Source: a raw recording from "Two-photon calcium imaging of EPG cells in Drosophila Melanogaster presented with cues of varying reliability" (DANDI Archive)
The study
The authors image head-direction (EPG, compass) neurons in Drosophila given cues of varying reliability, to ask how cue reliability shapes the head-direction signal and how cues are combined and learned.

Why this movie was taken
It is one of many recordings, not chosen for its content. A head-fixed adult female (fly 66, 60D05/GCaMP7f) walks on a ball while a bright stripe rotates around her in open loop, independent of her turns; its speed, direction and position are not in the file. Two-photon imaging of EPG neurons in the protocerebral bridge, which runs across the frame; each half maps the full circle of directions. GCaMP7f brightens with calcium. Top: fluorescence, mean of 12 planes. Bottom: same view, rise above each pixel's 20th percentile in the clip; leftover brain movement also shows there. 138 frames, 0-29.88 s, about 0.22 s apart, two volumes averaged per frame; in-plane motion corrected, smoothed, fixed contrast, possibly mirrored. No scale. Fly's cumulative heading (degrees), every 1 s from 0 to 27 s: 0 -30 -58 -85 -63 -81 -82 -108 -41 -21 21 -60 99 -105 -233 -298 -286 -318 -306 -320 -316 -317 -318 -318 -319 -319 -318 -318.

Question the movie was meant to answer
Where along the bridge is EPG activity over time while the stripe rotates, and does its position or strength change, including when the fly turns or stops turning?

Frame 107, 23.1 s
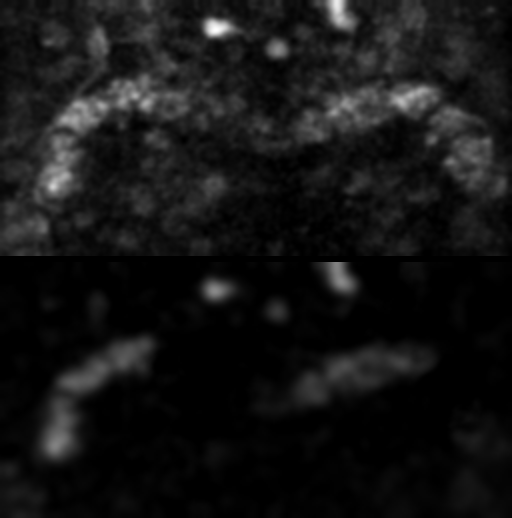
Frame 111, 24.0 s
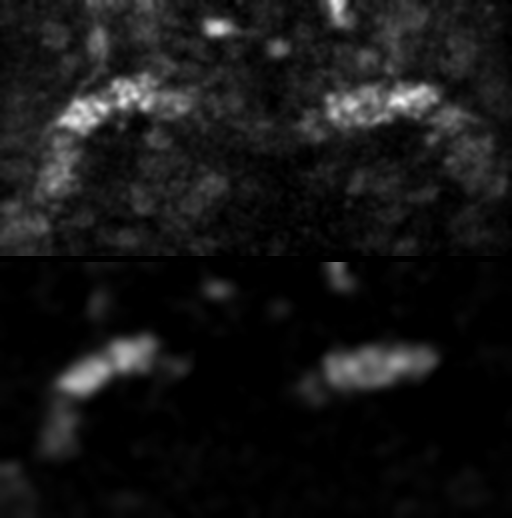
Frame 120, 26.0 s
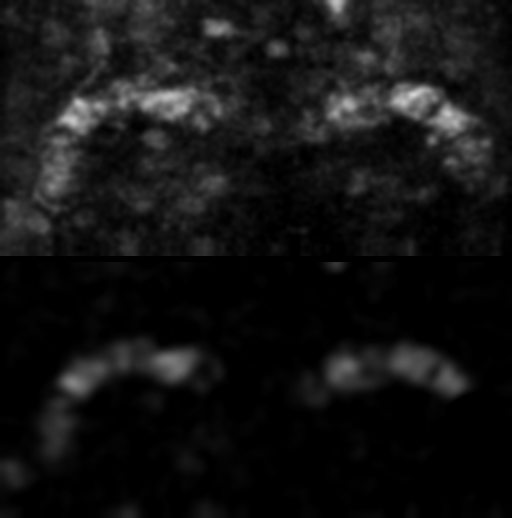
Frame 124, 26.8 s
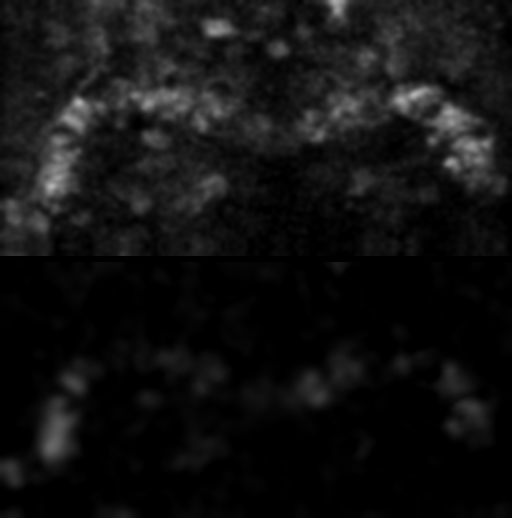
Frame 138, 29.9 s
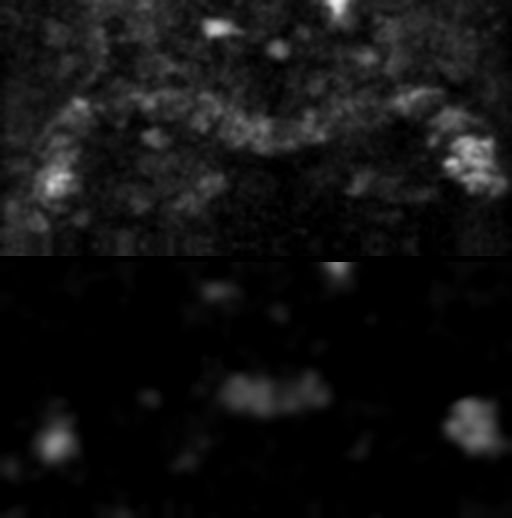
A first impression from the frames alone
The bump splits, nearly goes out, and re-forms elsewhere while the fly is not turning. Seen: between 24.6 and 26.4 s each half develops two maxima with a dimmer glomerulus between them. The dip is clearest in the left half. By 26.8 s the forward maximum has collapsed and the whole bridge is close to its dimmest. Activity then rebuilds in the left lateral arm and near the right midline, and by 28.1 s it is a narrow bump at the seam. Sampled heading is flat at -318 or -319 degrees up to 27 s. Inference: this looks more like one site dying while another grows (a winner-take-all relocation) than like a bump sliding between neighbours. The rear maximum was already active when the forward one died, and the seam was reached sooner after the mid-bridge position than in the previous lap (about 3.5 s against about 6 s). A backward jump is therefore at least as plausible as a forward crossing. A single-bump ring attractor should rarely hold two peaks, so a transient two-peak, low-amplitude state may mark a conflict or reset between the remembered heading and the stripe.

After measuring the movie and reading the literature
A fly's compass signal briefly splits in two
In one fly that was not turning while a bright stripe circled it, the patch of activity marking its heading weakened, showed two separate peaks for about half a second to a second, and re-formed at the rearward one.

Two limits first. Stripe position is not in the file, so the proposed cause cannot be tested. And a wide jump of one bump, seen through slow calcium, can imitate a brief split, so coexistence of two bumps is not settled. The claim rests on one event in one fly.

The compass normally carries one patch of activity per bridge half. Here the fly is not turning (heading flat to 27 s; none given later). Folded onto one ring, the bump sweeps forward to about 143 deg by 24.9 s, broadens, and hollows out. One-bump R2 drops below 0.5 in 4 of 138 frames, all within 26.0-26.6 s, when two bumps 150-180 deg apart explain 0.75-0.91. Both halves pass a peak/trough test there and nowhere else at the standard setting. All 24 combinations of normalisation and threshold flag some of f121-123, but dF/F gives only one or two event frames, and unnormalised data also flag f48 or f49. The hollow is where the previous lap was brightest, so it is not a dim glomerulus. Vector length and tallest peak reach their movie minima; total fluorescence does not. The front site then dies, the rear one holds, and the bump slides back to about 348 deg.

A continuous slide never gave two peaks in simulation. A 170-180 deg jump with 0.6-1.0 s decay gave up to three such frames at full amplitude, but usually none or one at this event's low amplitude. Rear and front both recover from 24.9 s while the middle declines, which favours real competition. The antiphase test for alternation is inconclusive (r=-0.19, -0.14).

Could processing make it? Averaging two volumes could blend alternation. Plane averaging reduces focus effects but does not remove them. Per-position normalisation changes the duration of the split, not its presence. The brain shifts by about 5 raw pixels from 24.7 s; it stays displaced while a normal single bump is seen later, so motion may add to the dimming but poorly explains the split.

Another clip of this fly shows a fading relocation (vector length 0.03), but the two-half test passes one frame at one threshold and none at stricter ones. Three clips of other flies are not informative.

Jumping, fading and competing bumps are known (PMC5306390; gain changes in mouse resets). What is left as new is one resolved two-peak transition with a single stripe and no turning. Unaveraged volumes and stripe azimuth would decide it.

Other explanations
1) Single bump jumping, with a lingering calcium trace (about 25%). For: simulations give up to 3 two-peak frames. Against: rear and front both recover from 24.9 s, before the front collapses; rarely works at the event's low amplitude.

2) Fast alternation between two sites inside or between frames (about 10%). For: 0.4 s alternation gives about 3 two-peak frames. Antiphase test: rear against front r=-0.19 left, -0.14 right over 10 frames: weakly negative, neither supports nor excludes it.

3) Brain motion or focus (about 10% for the split; a larger share possible for the dimming). For: in-plane shift starts with the broadening, and non-bridge bodies change slowly. Against: 12 planes 5 um apart averaged; both halves agree; image still displaced at 28-30 s while a normal single seam bump is present (r=0.94 with the earlier seam state); mid-bridge baseline 41.9 to 38.7 left, 45.6 to 44.7 right.

4) Constantly dim glomerulus: rejected.

5) Continuous backward slide throughout (about 3%): 0 two-peak frames simulated, though the last leg from about 45 to 348 deg looks like a slide.

6) Forward crossing (about 2%): no peak crosses bins 11-13.

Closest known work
Nearest opened: PMC5306390 (passages read), a spiking model that restates Seelig & Jayaraman 2015: the bump slides or jumps, locks onto one of two stripes, switches between them, and can fade and reappear. Same: discontinuous relocation and competition. Different, and left as new: a resolved transition with two separated weak peaks, with one stripe and no turning, in one fly.
PMC10060160 (opened): mouse head-direction network gain varies during cue-conflict resets; returns to baseline orientation after brief cue exposure. Different: mouse, known cue.
PMC11365315 (opened): model, large conflict gives winner-take-all.
PMC13450861 (opened): model, averaging fast excursions broadens the bump; supports rival 2.
PMC5440168 (opened): notes that cue jumps reset the bump.
PMC12321575 (opened): source.
PMC4704792 (Seelig & Jayaraman 2015): not in the open collection, not read.

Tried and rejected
Stripe speed from background light: no consistent peak at the protocol speeds. Bump-lap spacing of about 12 s fits several speeds. The looser BIC two-bump criterion flags f109-123 and ordinary broad bumps (f16-19, 47, 54, 55, 60, 128, 130), so it is not specific. Focus test from non-bridge bodies: slow drift, inconclusive on amplitude. The antiphase test was missing from the first version; run in a check, inconclusive. The claim that no single-bump movement could imitate the split is withdrawn: wide jumps can for up to 3 frames. 'Total bridge fluorescence near its lowest' is not true.

